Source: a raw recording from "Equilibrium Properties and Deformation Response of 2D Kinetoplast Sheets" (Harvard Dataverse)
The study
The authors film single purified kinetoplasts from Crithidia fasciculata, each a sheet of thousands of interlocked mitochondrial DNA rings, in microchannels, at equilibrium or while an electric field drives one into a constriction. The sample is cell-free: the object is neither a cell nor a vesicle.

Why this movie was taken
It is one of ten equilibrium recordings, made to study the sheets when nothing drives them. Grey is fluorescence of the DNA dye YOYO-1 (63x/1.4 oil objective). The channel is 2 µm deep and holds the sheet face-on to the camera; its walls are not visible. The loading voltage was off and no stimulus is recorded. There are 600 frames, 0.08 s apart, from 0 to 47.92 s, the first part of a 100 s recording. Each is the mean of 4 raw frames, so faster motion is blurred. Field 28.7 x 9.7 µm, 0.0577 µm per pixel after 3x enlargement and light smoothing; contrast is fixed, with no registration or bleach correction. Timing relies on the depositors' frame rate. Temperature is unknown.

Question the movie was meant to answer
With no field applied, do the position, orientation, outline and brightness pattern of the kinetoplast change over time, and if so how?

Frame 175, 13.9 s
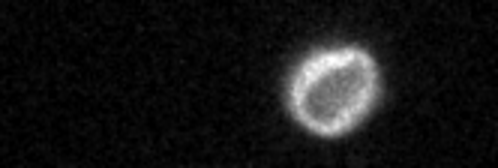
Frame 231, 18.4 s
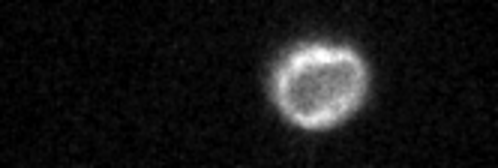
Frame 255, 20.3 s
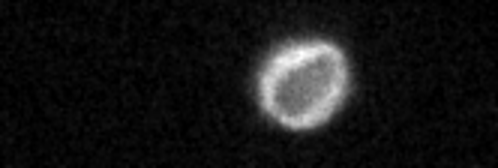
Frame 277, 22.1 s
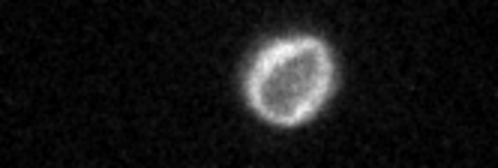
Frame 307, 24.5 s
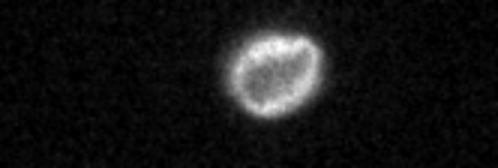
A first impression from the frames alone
The rim pattern turns faster than the sheet's own translational diffusion predicts for a rigid disk, so the bend axis itself may be travelling around the sheet. Seen: flank and outline turn together by about 25° from 13.9 to 17 s, by about 55° from 23 to 33 s, and by more than 10° between 36.9 and 37.5 s. Established: a thin rigid disk in bulk fluid has an in-plane rotational diffusion coefficient of roughly its edgewise translational one divided by radius squared. Inference: the 0.013 µm²/s from sideways jitter and a radius near 2.7 µm give about 0.0018 rad²/s, or typical turns of about 6° in 3 s, 11° in 10 s and 3° in 0.6 s. The observed swings, though picked as the largest, are about 4-5 times these. Notes 5, 8 and 9 called rotational diffusion sufficient without this comparison. Slit confinement slows translation more than spinning and may close much of the gap; shear could also turn the sheet. A more novel option is that the curvature axis of a soft cup precesses cheaply around the rim while the DNA turns less. Lockstep turning of outline and flank cannot exclude this, since one bend would make both.

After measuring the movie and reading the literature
DNA sheet spins roughly as a slit allows
The bright rim pattern of this DNA sheet does swing round by tens of degrees, but most of the "too fast" turning comes from comparing it with a disk in open water instead of in a thin slit; three other sheets with visible folds turn at about the slit rate, and a smaller excess in this one sheet is unexplained.

What could not be tested comes first. This movie holds no material mark, so whether the DNA turns with the pattern is untested, and no hydrodynamic calculation was made for a curved cup.

A kinetoplast is a soft sheet of interlocked DNA rings. Here one cup-like sheet drifts along a 2 um slit while its bright flank and corner swing back and forth. The first reader found the swings too large for a rigid disk with the same sideways jitter and suggested that the bend travels around the sheet.

The swings are real: about -28 degrees from 13.9 to 17 s, -60 from 23 to 33 s, +15 from 36.9 to 37.5 s. Lateral diffusion is 0.012-0.013 um2/s; angular diffusion is 0.006-0.012 rad2/s depending on lag and estimator, against the reader's 0.0018.

Most of the gap comes from the yardstick. Slit walls slow sliding more than spinning. A rigid flat disk at mid-slit has a ratio Dr R2/Dt of 2.35, or 3.0 when an effective 0.2 um gap reproduces the measured lateral diffusion; the near-bulk check gives 1.04. Three of three other sheets, whose folds and notches turn with the outline, have fine-feature ratios of 2.3-3.3. So fast turning by bulk standards occurs in 4 of 4 sheets.

M24 still stands out: 4.1, 4.6 and 4.8 at 0.24, 0.64 and 1.6 s, and 5.4 [4.1-6.8] by another split. This went against my reading, so I tested it. Synthetic movies with known motion show that the estimator is not biased. If the true ratio were 3.0, chance would give such values with p = 0.004, 0.016 and 0.07, before allowing for picking one sheet of four. An excess of about 1.4-1.8 times is therefore probably real. Wall contact near the cup's centre, weak shear from the drift, or partial travel of the bend could supply it; none is demonstrated.

Against a travelling bend, the de-rotated pattern changes by 3.3% of rim brightness, less than in folded M15 and M66 (5.0% and 4.5%). The search for texture turning differently was weak, missing 3% spots. A lab-fixed residual exceeds surrogates but has the same size in folded M15 and M66; its cause is unknown.

Frame averaging did not bias the ratio in synthetic data; the 48 s excerpt limits lags of 3 s and more. The source paper could not be read. The nearest opened paper (PMC12604670) marks maxicircles with quantum dots, a method that could decide the matter. Verdict: observation confirmed; travelling bend not supported but not excluded, about 10%.

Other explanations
A. Bend axis travelling around the rim while the DNA turns less: about 10%. For: the M24 excess survives the positive control; M24 is the one sheet of 4 with no obvious material fold. Against: the slit removes most of the discrepancy, and pattern form is stable. The search for texture turning by another angle is weak: injected spots of 3% were missed and 6% were only just visible. A lab-fixed residual beats surrogates in M24 (p<0.0025) and in M15 (p=0.005); its size is 0.70% of rim brightness in M24, 0.74% in M15, 0.70% in M66 and 0.19% in M35. Since it is as large in two sheets whose folds visibly turn, it is not evidence for non-turning DNA, but its cause was not found. 
B. Shear from the residual drift (0.36 um/s): perhaps 10% as a contributor to the excess; not testable without walls. Correlations of turning with lateral motion or position reach only 0.35-0.43 in size at 5 s, where few intervals are independent. 
C. Noise or outline wobble: raises m=2 at short lags, but fails as the cause of the large swings, since octant pairs share the turning (r at least 0.986), or of the fine-feature excess. The m=2 short-lag ratio in M24 (8.4) exceeds the noise bias, but M35 reaches 7.9, so wobble is not special to M24. 
D. Frame-rate error: scales Dr and Dt alike and leaves the ratio unchanged.

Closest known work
Nearest: PMC12604670 (opened, passages only; Nucleic Acids Res 2025). Quantum dots on maxicircles of kinetoplasts in glycerol solution; motion about the sheet's centre is subdiffusive with a plateau near 0.2 um2. Same: material marks followed on kinetoplasts. Differs: no 2 um slit, and no ratio of sheet rotation to translation in the passages read. 
PMC6394751 (opened, passages only): resistance tensor for thin particles in Hele-Shaw channels, gap friction 2 eta/h per area; for a disk this term alone gives R2 zeta_t/zeta_r = 2 (my arithmetic). Differs: driven, rigid printed particles, no Brownian ratio. 
Soh and Doyle 2021 on slit confinement of catenated DNA was seen only in a reference list, not opened. No travelling bend in a kinetoplast turned up in ten searches. Left as possibly new: the ratio of angular to lateral diffusion in four kinetoplasts, and the excess in one.

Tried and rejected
Bulk-disk yardstick: rejected. Free-draining sheet: moves the ratio towards 2, so cannot explain the excess. Rotation at another fraction of the pattern angle: every M24 band peaks at 1.0, but the template is built at 1.0, so this is not a test of material turning. Lab-fixed residual as non-turning DNA: rejected because M15 and M66 show the same size. Tracking bias as cause of the M24 excess: rejected by synthetic movies. Estimator spread remains: Dr at 0.24 s ranges 0.0061-0.0095 by sector split. Averaging of raw frames: synthetic frames averaged two motion sub-steps, with no bias in the fine-feature ratio; true raw-frame repeats were not modelled. Excerpting: only 48 of 100 s were available, so ratios at 3 s and beyond rest on few intervals. The Compression movie was not opened because it is driven.

